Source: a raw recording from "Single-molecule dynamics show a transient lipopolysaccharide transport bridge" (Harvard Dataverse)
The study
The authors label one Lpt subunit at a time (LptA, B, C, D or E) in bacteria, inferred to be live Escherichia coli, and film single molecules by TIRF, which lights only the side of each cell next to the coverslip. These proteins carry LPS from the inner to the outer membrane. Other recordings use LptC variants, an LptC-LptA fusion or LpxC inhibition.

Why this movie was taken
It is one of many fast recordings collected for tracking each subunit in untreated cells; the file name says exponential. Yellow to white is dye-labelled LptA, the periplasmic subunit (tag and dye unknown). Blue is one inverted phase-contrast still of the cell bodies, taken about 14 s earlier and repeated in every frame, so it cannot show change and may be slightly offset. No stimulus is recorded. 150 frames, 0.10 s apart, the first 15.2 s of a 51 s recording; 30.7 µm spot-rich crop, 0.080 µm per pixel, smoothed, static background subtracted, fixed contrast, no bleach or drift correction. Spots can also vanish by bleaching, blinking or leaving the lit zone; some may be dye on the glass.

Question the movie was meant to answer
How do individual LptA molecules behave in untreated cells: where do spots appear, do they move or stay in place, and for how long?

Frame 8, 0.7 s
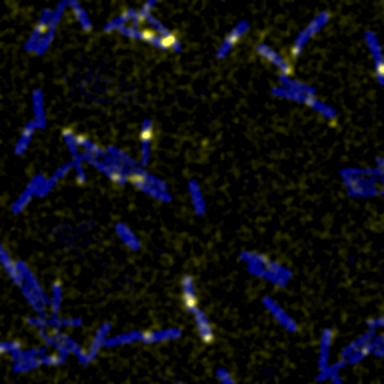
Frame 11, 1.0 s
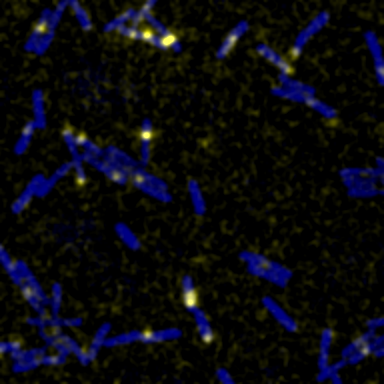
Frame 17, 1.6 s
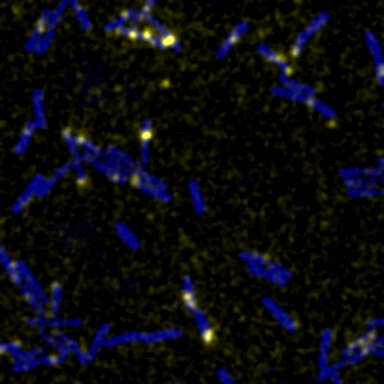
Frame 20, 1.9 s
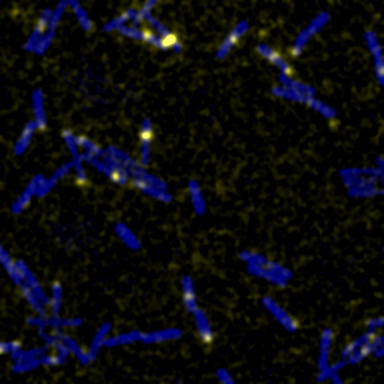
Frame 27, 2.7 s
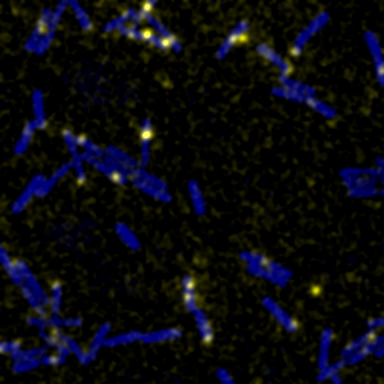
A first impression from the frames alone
A class of LptA stays lasts a few seconds, between sub-second visits and whole-movie retention: candidate finite bridge lifetimes. Frames: several sites fill during the movie and empty in place seconds later. The triangle's cell-end cluster gains at 0.6 s and is lost by 3.6 s; LptA in the cell pair settles from 7.0 to about 8.6 s with a polar neighbour from 6.8 to 9.8 s; the clump site is occupied from about 13.1 to 14.6 s; the end-to-end junction is occupied from 11.5 s to the end (cut off). Inference: if these are single molecules, LptA attachment is neither permanent nor a brief collision, so bridges may form and dissolve over seconds. Bleaching, blinking and stuck dye give the same appearance, and cell-free spots vanish on similar times.

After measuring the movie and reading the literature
LptA spots stay seconds; why they vanish is undecided
Labelled LptA spots on bacteria do appear, hold still for about one to several seconds and vanish, but this movie cannot show whether the protein let go or its dye went dark.

What cannot be decided comes first. The reader proposed that LptA spots which settle on cells and vanish seconds later give candidate bridge lifetimes. That needs bleaching separated from release, by several frame intervals at equal exposure or by fixed cells and the covalent fusion. None was available, and the tests I could run conflict.

The events themselves are seen. All five named sites are occupied as described, and four of five empty within the clip. Three of five are single unbroken stays; the triangle cluster and the shifting cell-pair spot are not clean single-molecule cases. The same seconds-long tail appears in three of three other LptA movies. It is a broad distribution rather than a separate class: 359 on-cell stays fit components of about 0.36 and 3.1 s.

Two results point to the dye. Spots clearly away from cells have a similar slow time of 3.0 s (n=38), and on-cell light in two of three movies decays in 3-4 s. This meets the reader's own refutation criterion only loosely: for stays of at least 1 s the on/off ratio is 0.74, with an interval of 0.44 to 1.24.

Other results point away from it. Twenty of 25 spots that last the whole clip keep at least 85% of their signal, and start-present spots of ordinary brightness survive 4.6 to 8.2 s. A common 3 s bleach time forbids both, unless those spots are more stable objects. One movie shows no 3-4 s decay. Counting shorter stays, on-cell stays are briefer than off-cell ones. A search for light reappearing beside ended stays was inconclusive. I therefore withdrew an earlier conclusion that bleaching dominates. A mixture is the most that the data support.

Processing cannot create the steps: drift and repeated frames are excluded, nothing is projected in time, and synthetic spots are recovered. It can distort durations. Smoothing, display clipping and saturation blur brightness; thresholds shift the times; and the 15 s spot-rich excerpt cuts off long stays (35 of 359) and favours crowded places.

The idea is the source study's own. Its title calls the bridge transient, and its record lists slower recordings for lifetimes with fusion and LpxC sets. I could not open the paper. The nearest paper that I opened, PMC12498426, cites it for LPS extending bridge lifetime. Nothing is left as new except uncorrected durations in four movies. That any of these sites is a bridge is untested here.

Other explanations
1. Release dominates (about 25%). For: non-fading whole-movie spots, longer-lived start-present spots and shorter on-cell than off-cell stays when short ones are counted. Against: for stays of at least 1 s no on/off difference was found. The test for light reappearing around ended stays did not find it: +0.38 (-0.78 to 1.62) after, +1.32 (-0.07 to 2.66) before onset; both include zero.

2. Bleaching or blinking dominates (about 15%). For: similar off-cell slow time; refilling within 0.16 µm is similar, 62/187 on and 9/22 off. Against: the four points above.

3. Dye or protein stuck to glass under cells explains most stays (about 5%). For: similar spots occur off cells, one losing light in two steps at (207,39). Against: 359 on-cell vs 38 clearly off-cell stays, with cells covering 15-28% of the field. The area between 3 and 8 px from cells was not classed, and out-of-outline cells could hide in 'off'.

4. Linking, threshold or overlapping spots create the durations (about 5%). Against: raw steps and synthetic recovery. It does affect two of five named sites, and tau beyond 1 s varies 1.8-2.9 s on and 1.6-5.8 s off with settings.

5. Leaving the lit zone: not excluded; abrupt loss in place makes it less likely but is no test.

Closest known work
- PMC10842706 (source; could not be opened). Same: transient Lpt bridges from single-molecule data. Differs: dedicated lifetime recordings; this clip has no bleach control.
- PMC12498426 (nearest paper opened, passages). Same: cites the source for LPS extending bridge lifetime. Differs: its own data are in vitro NMR and ATPase work. Nothing biological is left as new here beyond uncorrected 10 Hz durations.
- PMC11898776 (passages). Cites the source for bridge formation in E. coli; no dwell times in what I read.
- PMC8727689 (passages). LptA is degraded when the machine is incomplete; no single-molecule kinetics in what I read.
- PMC5147803 (abstract only). TonB and FepA mobility in E. coli; same kind of assay.
- PMC13742822 (only a short record available) and PMC10794137: no match for lifetime words.

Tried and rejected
- My first draft said bleaching mainly sets the durations (65%). A check spoke against it: whole-movie spots do not fade and start-present spots outlast 3 s. Withdrawn.
- My first draft also leaned on whole-movie spots being multi-dye because brighter; brightness overlaps. Narrowed.
- Light redistribution at onset and ending: inconclusive.
- LptE as immobile reference: 17 stays. LptC: tau 0.52 s on cells, 0.98 s off; conditions may differ, no subunit claim.
- Survival by brightness: no trend on cells (2.25, 1.77, 2.72 s); off-cell bins of 3-16.
- Per-movie on/off ratios at 1 s: 0.86, 0.45, 1.39, all intervals include 1.
- Off-cell start-present spots as bleach reference: 4 spots in all.
- Searches for another LptA dwell time: none found.

